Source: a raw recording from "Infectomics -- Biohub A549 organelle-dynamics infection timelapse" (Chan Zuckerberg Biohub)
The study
A collection of live timelapses of A549 human lung adenocarcinoma cells carrying fluorescent organelle reporters, made to follow organelles and viral infection over time. Each field pairs light-sheet fluorescence with label-free phase imaging. With this marker, six uninfected control fields (well C1) and six Zika fields (MOI 5, well C2) were filmed.

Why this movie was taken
It is one of the Zika fields, not selected for what it shows. Top panel: green = G3BP1, a cytosolic protein that gathers in stress granules; magenta = mCherry viral infection sensor. From general knowledge, not the record, such sensors are anchored in the endoplasmic reticulum and move into the nucleus once cut by the viral protease. Bottom panel: label-free phase of the same field, one plane. 66 frames, 10 min apart, from 3 h to 13.83 h after infection (taking the archive's 'hours post perturbation' as the first frame); 0.187 µm per pixel. Fluorescence is a projection that may not span the whole cell depth, at gamma 0.7; bright parts can saturate. Bleaching, drift and focus are uncorrected. Fields of one well may overlap.

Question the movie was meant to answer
Do the distributions of G3BP1 and the sensor, and the cells' appearance in phase, change over these hours, and if so when and in which cells?

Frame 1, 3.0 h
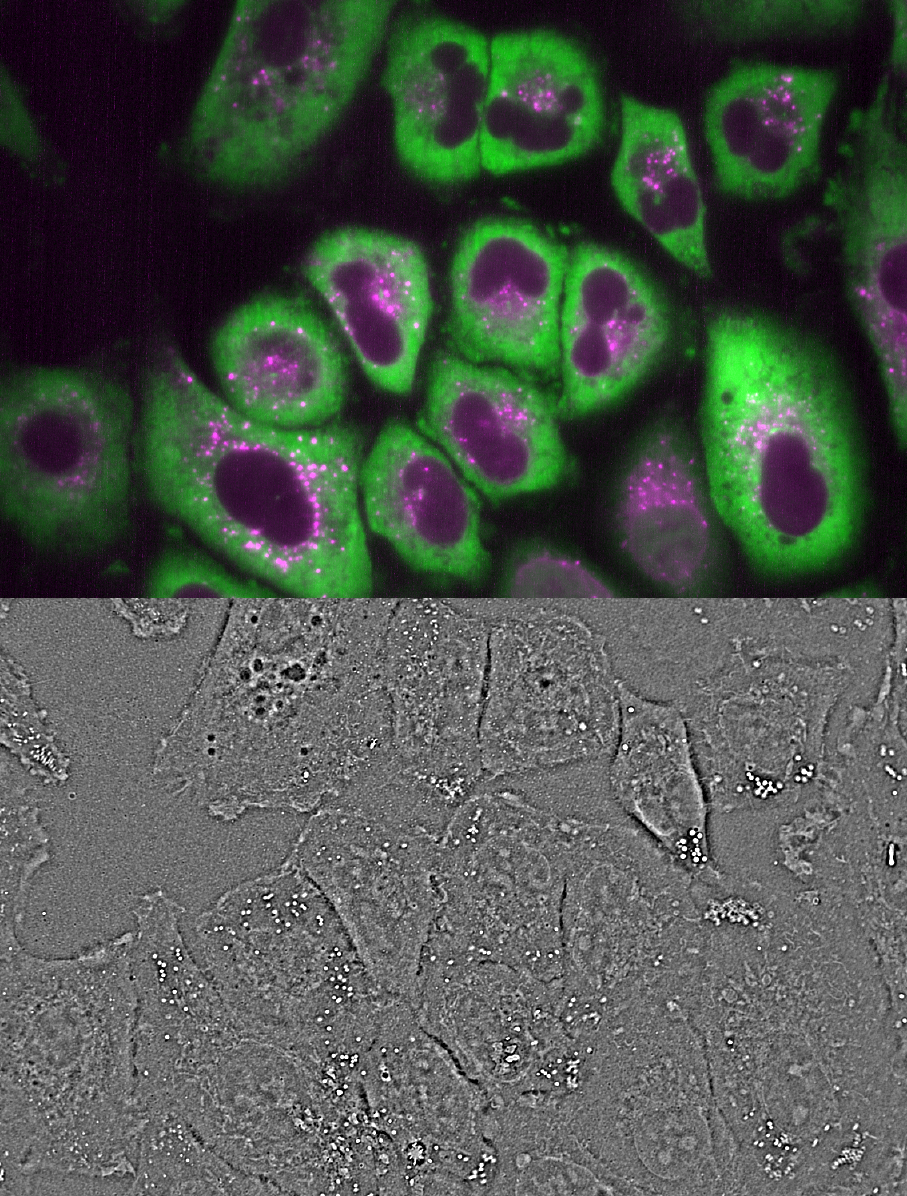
These A549 lung cells carry G3BP1, an RNA-binding protein that is normally spread through the cytosol. It condenses into stress granules when translation stalls and untranslated mRNA accumulates. Zika brings in a positive-strand RNA genome that is translated and copied at the ER. From other work, double-stranded replication intermediates can activate PKR and halt translation, yet Zika and related flaviviruses often restrain granule assembly (PMC6613768, PMC5225315). The mCherry sensor should report the other side of this contest: once viral protease cuts it off the ER, it should collect in the nucleus. The movie therefore asks whether protease activity, granules and cell damage appear, and in what order.

At 3 h the cells look unstressed. G3BP1 fills the cytoplasm smoothly, with no clear granules, and is excluded from nearly all nuclei, many of them lobed; its level varies between cells, probably from uneven expression. The sensor is brightest in perinuclear puncta, perhaps lysosomes, where mCherry resists degradation; a fainter haze outlines many nuclei, as expected of a pool anchored in the ER and nuclear envelope. Nuclei hold little of it, so there is no convincing sign of cleavage. In phase the cells are spread and attached, with refractile, probably lipid-rich droplets, and one cell contains dark vacuoles. At MOI 5 most cells have probably met virus, but nothing here yet identifies which are infected.

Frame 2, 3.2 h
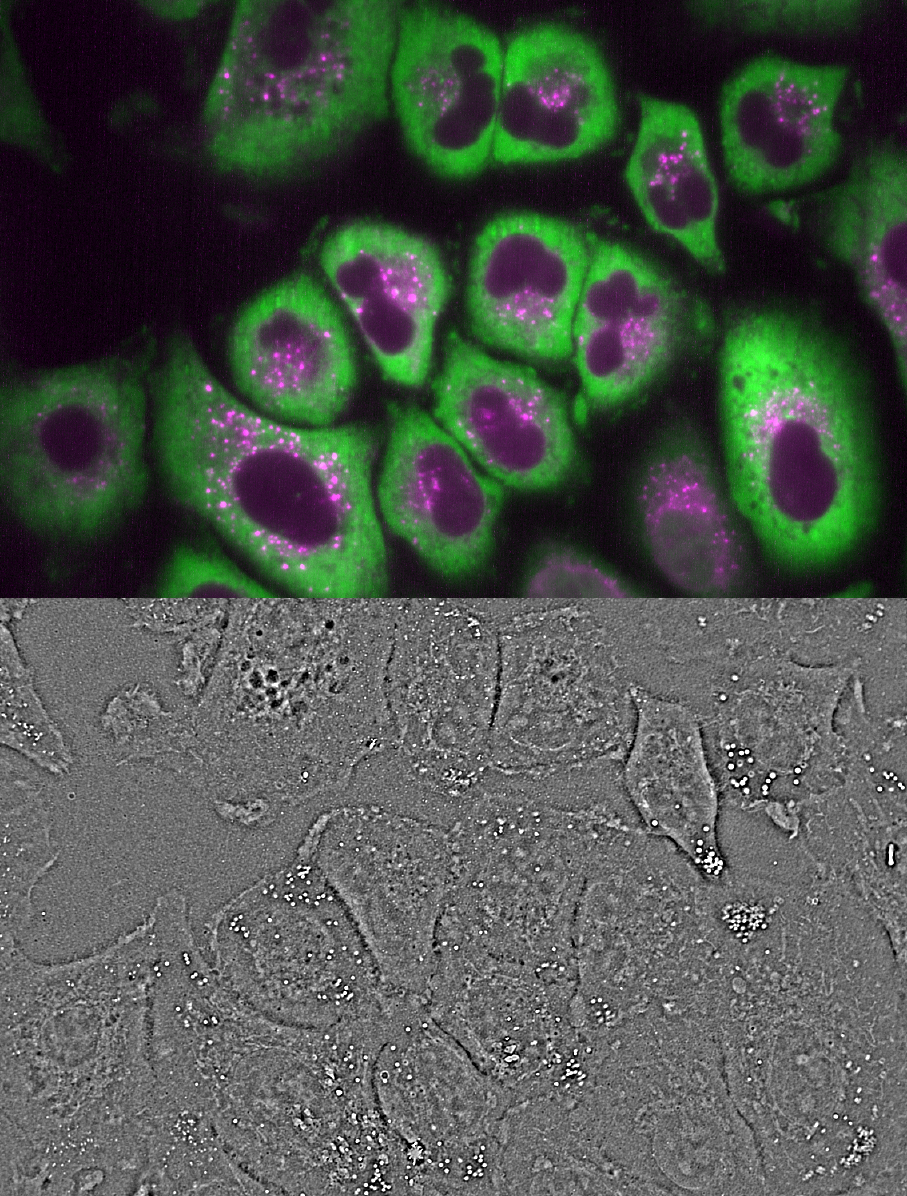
The cells still show no stress or protease response. G3BP1 remains smooth through the cytoplasm, so no widespread translational arrest has condensed it, and the sensor has not built up in nuclei over these ten minutes. All cells are displaced together, which is stage drift rather than migration.

Within that shared shift, the sensor puncta rearrange beside the nuclei but stay clustered there. This fits endosomes or lysosomes being carried along microtubules, although puncta moving in and out of focus could add to it. The cells' thin margins also remodel in phase, most clearly around the vacuolated cell, as expected of attached, living cells.

One weakly expressing cell low in the field has a greyish nucleus about as bright as its cytoplasm. That nucleus looked the same at 3.0 h, so it is a baseline difference, perhaps out-of-focus cytoplasm or background, and not evidence of new cleavage.

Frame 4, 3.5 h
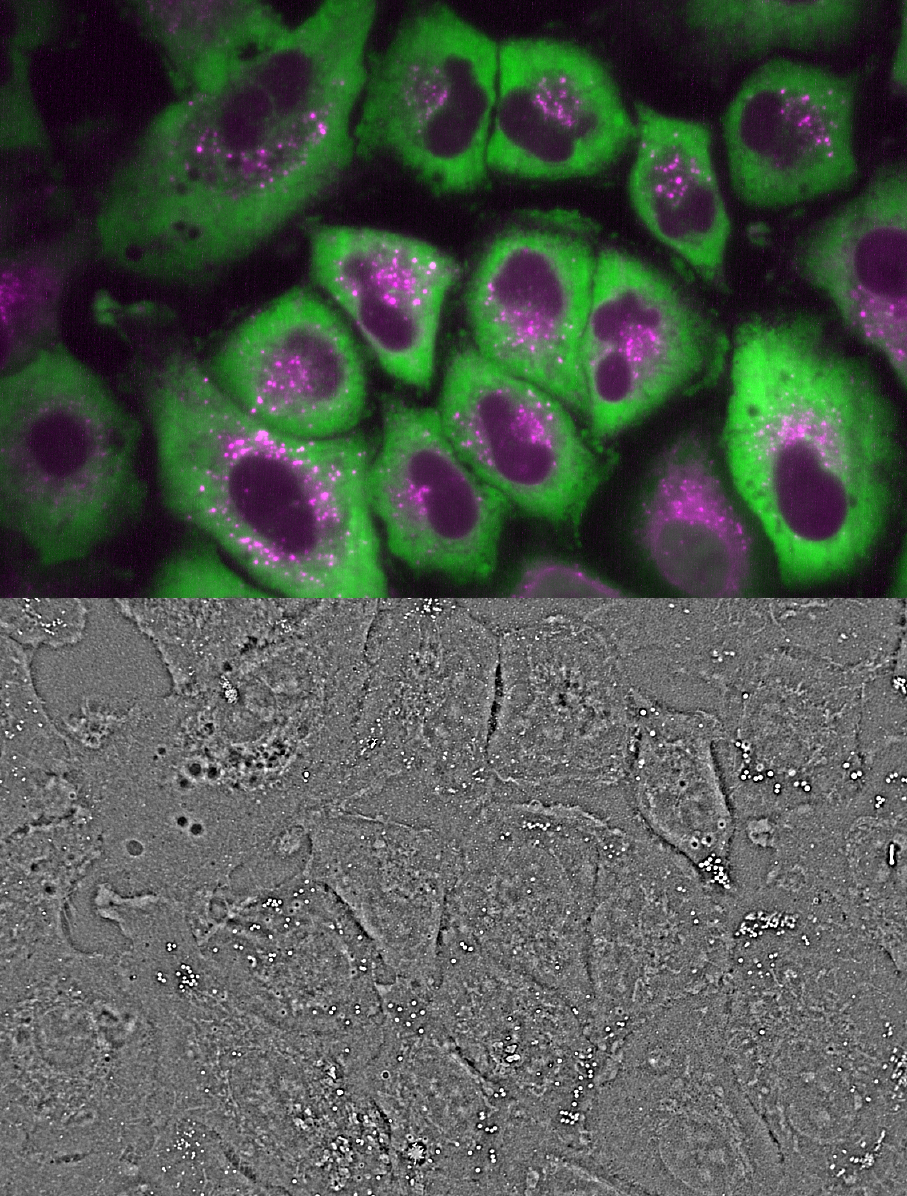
The vacuolated cell is now migrating, which a badly stressed cell would be unlikely to do. Its broad front advances into the open space, well beyond the small displacement of its neighbours, and two adjoining nuclei come clearly into view behind it as it lengthens. Actin-driven protrusion at the front, with the nuclei pulled along behind, would explain this. Its dark vacuoles in phase match round holes in the G3BP1 signal, so they are compartments that exclude cytosol. Several now lie far forward in the cell. Macropinosomes or swollen endosomes are likely, but nothing links them to Zika. A dim cell carrying sensor puncta has also come into view at the edge of the same gap.

The infection readouts have not changed: G3BP1 stays smooth, and the sensor does not fill nuclei. Its puncta crowd closer to the nucleus in the large spread cell, consistent with inward transport along microtubules. Several lobed nuclei change outline, most clearly one that becomes nearly oval, through deformation or a shift in focus.

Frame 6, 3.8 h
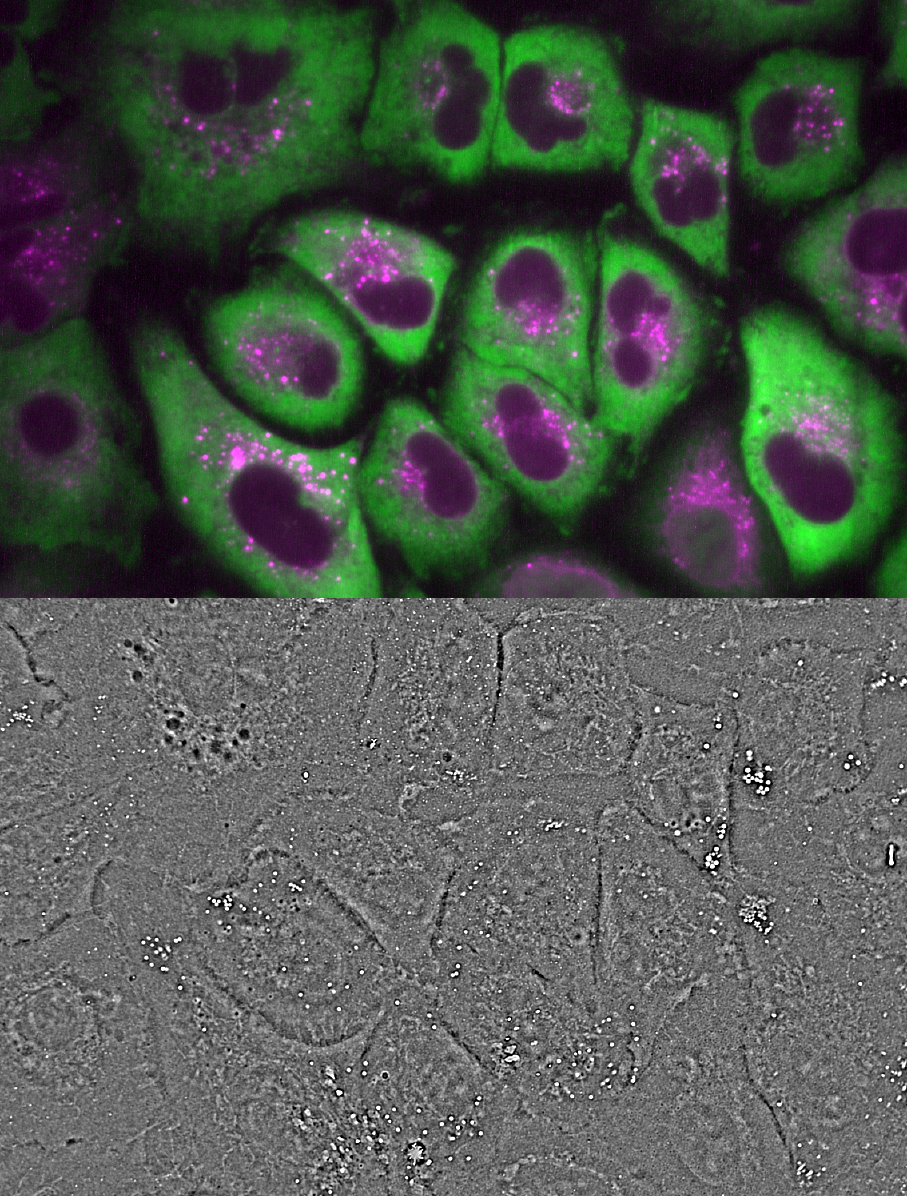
The vacuolated cell has abandoned its advance. It withdraws the long front from the gap and spreads broadly, while its paired nuclei shift mainly sideways, by about 6 µm, and the vacuoles regroup beside them. The advance was therefore a transient protrusion, probably ended as actin growth switched to another edge. Its fainter G3BP1 fits a flatter cell, though focus could contribute. The dim, sensor-bearing cell meanwhile moves further into view.

Contacts are also being remodelled. The large spread cell and its oval neighbour draw apart, opening a dark cleft within ten minutes that then widens, while the cell above extends a thin process and its nucleus turns. In the large cell, sensor puncta gather on one side of the nucleus, which becomes indented there. Indentations in several other nuclei also face puncta, suggesting that a centrosome-centred organelle cluster presses into them.

G3BP1 remains without clear granules and the sensor has not filled nuclei, so this motility is not evidence of infection.

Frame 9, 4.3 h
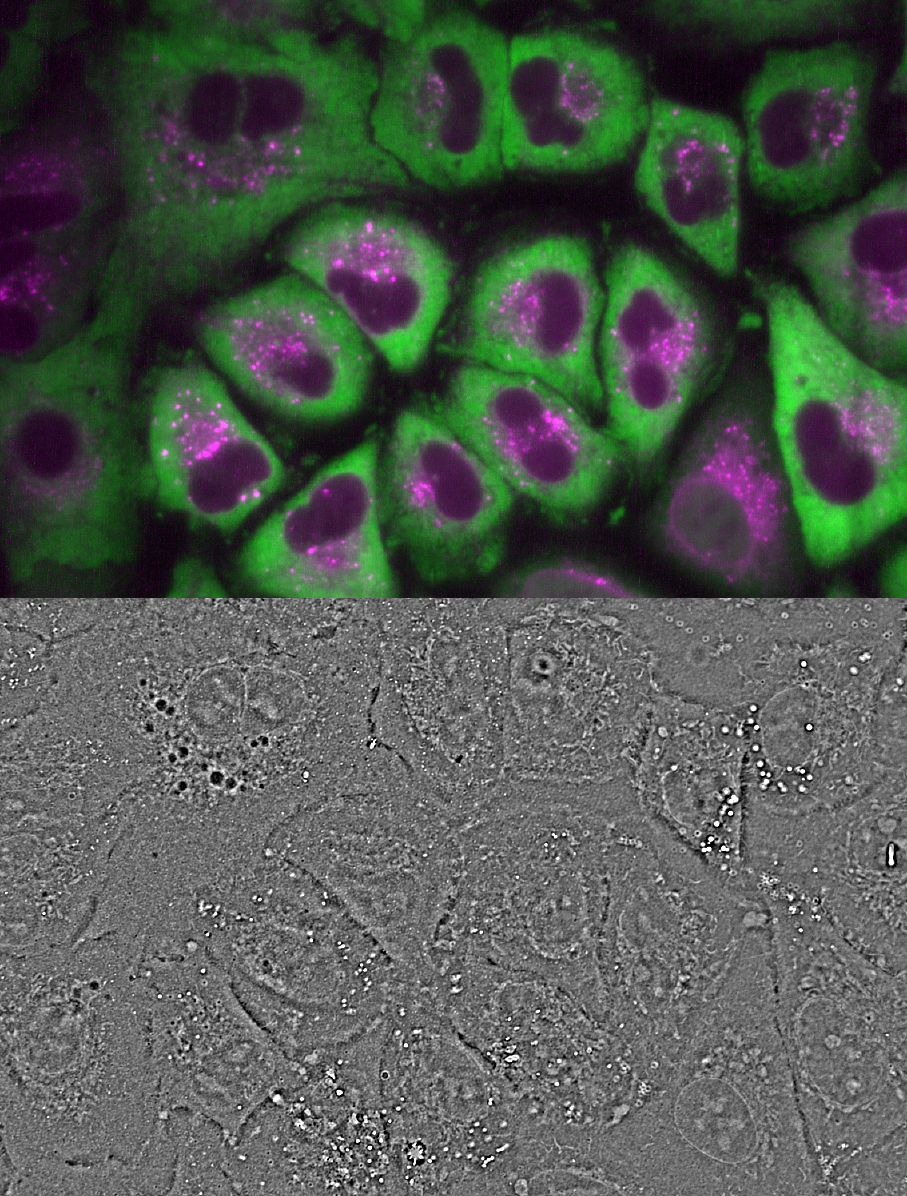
The large cell with the indented nucleus divides, so at least this cell can still complete mitosis. Its nucleus is intact at 3.8 h. By 4.0 h the envelope has broken down, and G3BP1 floods in around a dark, irregular patch, probably the condensed chromosomes. By 4.2 h there are two daughters with small nuclei. By 4.3 h these nuclei have swollen and again exclude G3BP1, as expected once envelopes and nuclear transport recover, and the daughters re-spread. Sensor puncta split into unequal groups on either side of the chromosomes, and one daughter inherits most of them, consistent with vesicles partitioned by position rather than counted.

The cleft described at 3.8 h was therefore probably this cell retracting before mitosis, not ordinary contact remodelling.

The binucleate vacuolated cell spreads until it abuts the neighbouring pair. Neither daughter forms clear granules or accumulates sensor in its nucleus, and the other cells show no infection response either.

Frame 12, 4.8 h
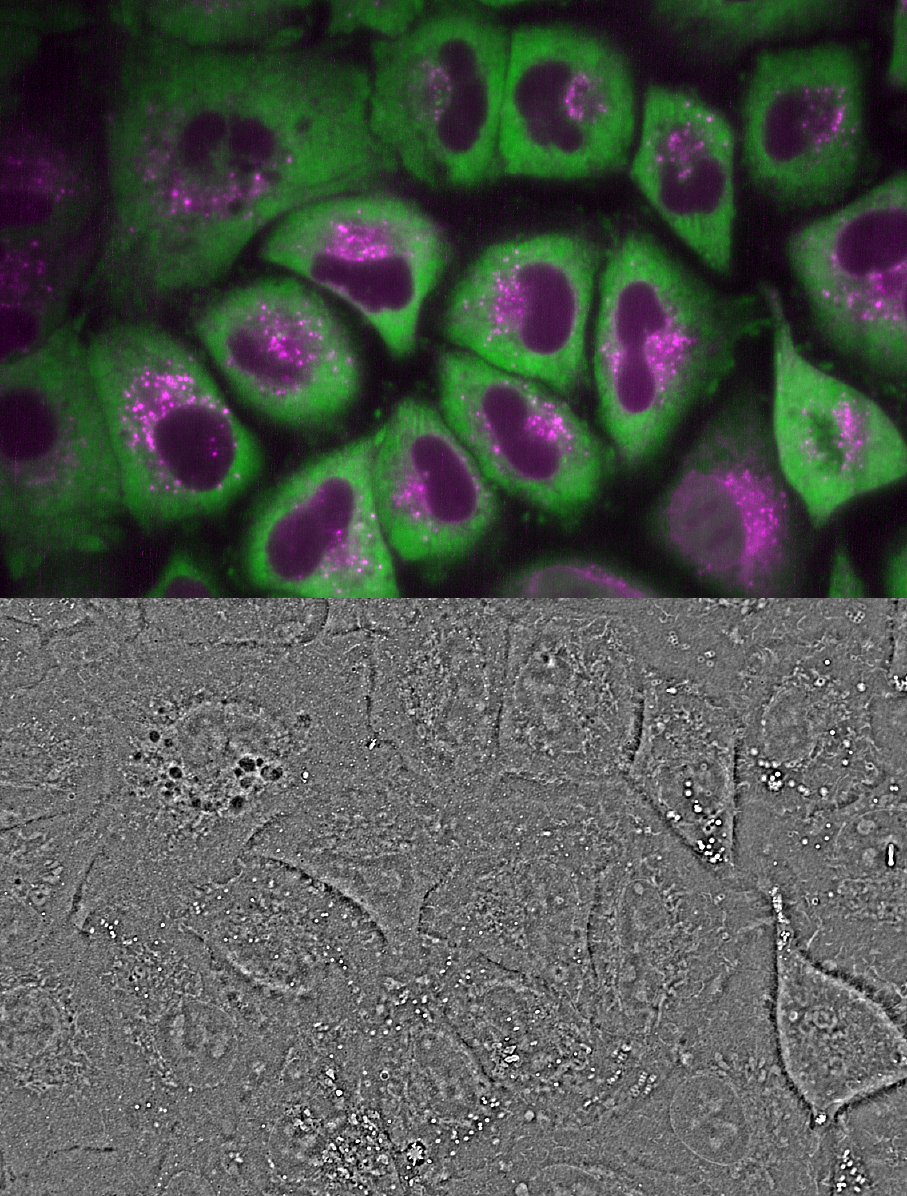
A second cell, the strongly G3BP1-expressing one at the edge of the group, enters mitosis between 4.7 and 4.8 h. Its lobed nucleus first becomes rounder. The envelope then opens within one ten-minute interval, so G3BP1 surrounds an irregular dark patch, probably condensed chromosomes, with sensor puncta beside it. At the same time the cell pulls in its lower end and leaves a thin tether at the top, and its edges become strongly contrasted in phase, as expected when adhesions are released and the cell thickens. The G3BP1 signal dims, perhaps through redistribution into the former nuclear space and a change in shape or focus. The neighbour with the constricted nucleus extends a thin process toward the vacated gap.

The nuclei of the vacuolated cell also become less distinct, with cytosolic signal between and below them. Early envelope breakdown or overlying cytoplasm could explain this.

There are still no clear stress granules. Nuclear sensor stays flat in most cells, but in the weakly expressing cell it edges up to match the cytoplasm, a change too small to separate from focus yet.

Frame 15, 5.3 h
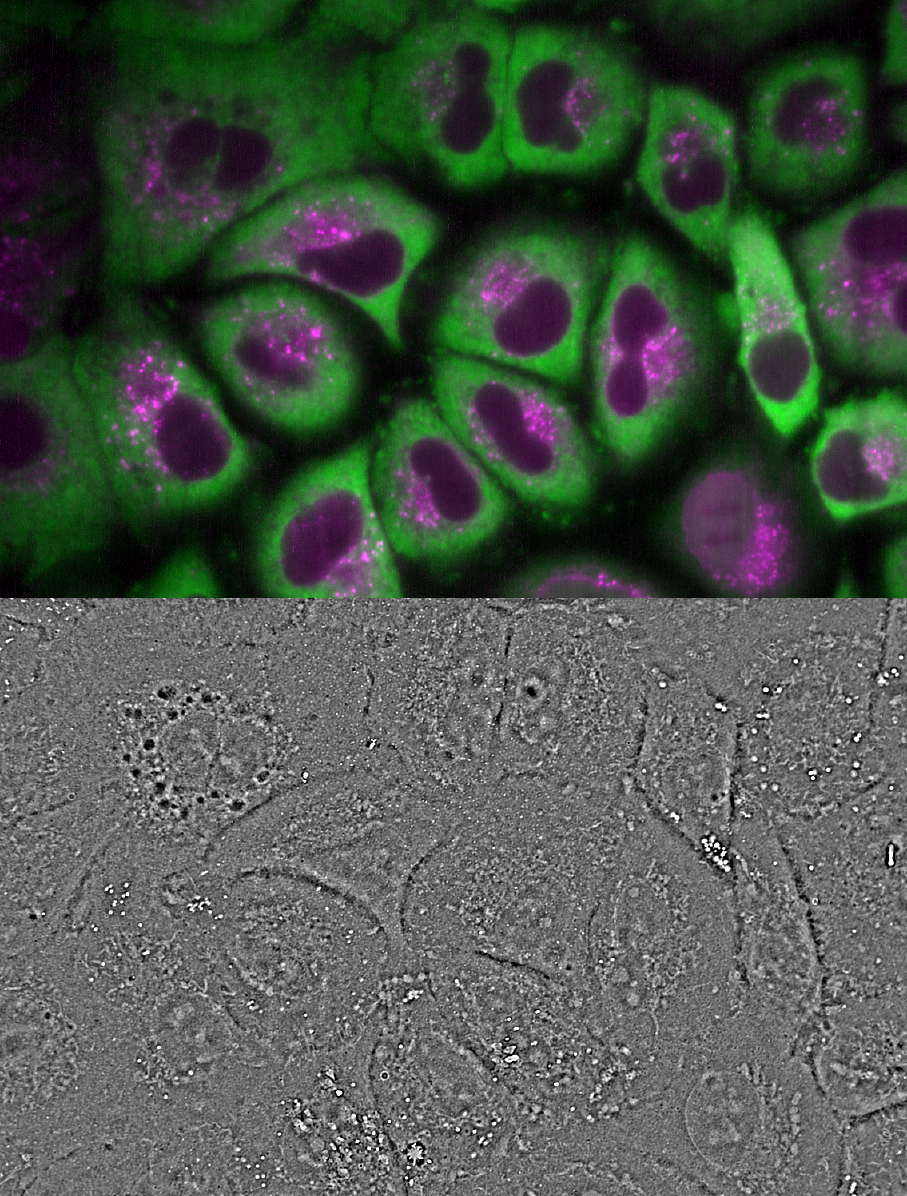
The second mitotic cell completes division quickly. By 5.0 h two compact daughters lie where the parent was, with small nuclei. By 5.2 h those nuclei have enlarged and again exclude most G3BP1, consistent with resealed envelopes and resumed nuclear transport. The upper daughter then elongates along the gap toward the cell above, its nucleus toward the rear and sensor puncta ahead of it. Its strong G3BP1 signal probably reflects a thick, narrow cell rather than granules. The other daughter keeps the denser puncta cluster, another unequal inheritance.

The vacuolated cell again shows two distinct nuclei, so envelope breakdown is now unlikely there; its vacuoles redistribute into a ring around both.

The weakly expressing cell's nucleus is now nearly half again as rich in sensor as at 4.5 h, with darker bars inside, probably nucleoli. This is a candidate for early cleavage, but its raised baseline and possible focus changes leave it uncertain. Other nuclei show no comparable gain, and no clear stress granules form.

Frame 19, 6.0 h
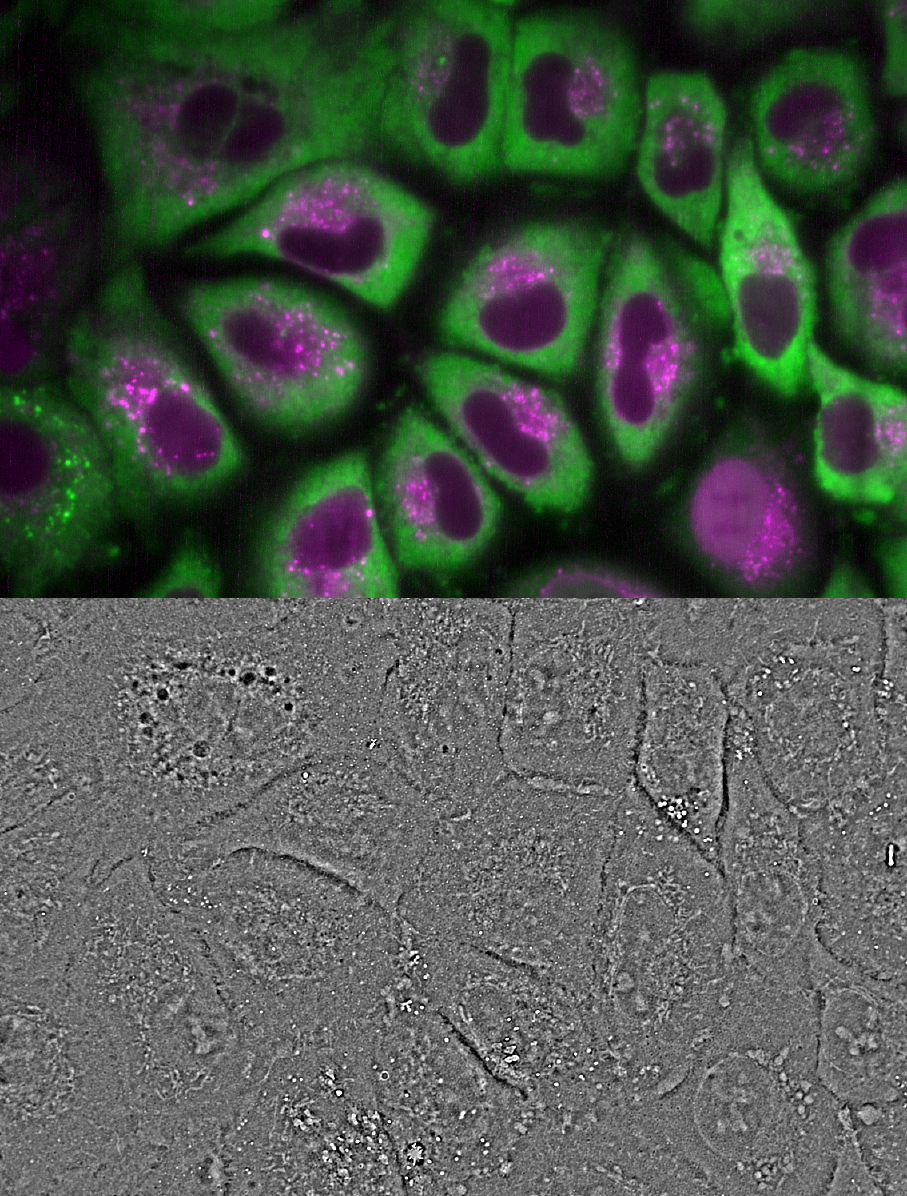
A stress response now begins in one cell, the spread cell at the field edge next to the first mitotic pair. Its G3BP1 is smooth through 5.7 h, scattered granules appear by 5.8 h, and by 6.0 h they are brighter around the nucleus. Translation has probably stalled, releasing mRNA that condenses with G3BP1. PKR sensing viral double-stranded RNA is a plausible trigger, but unrelated stress is possible. The cell carries little sensor, yet its nucleus, level with the cytosol at 5.7 h, is about half again as bright by 6.0 h. Protease activity may therefore be starting together with the granules.

The weakly expressing cell's nucleus gains sensor steadily while the cell stays attached. This strengthens the case for protease cleavage. It forms no clear granules, but its low G3BP1 could hide small ones. The two daughters of the first division begin to follow together: the puncta-rich one's nucleus roughly doubles its sensor from 5.3 h, and its sister, the lobed cell at the lower edge, shows a smaller rise.

The daughters of the second division keep remodelling; the lower one extends a process toward its sister, so motility persists.

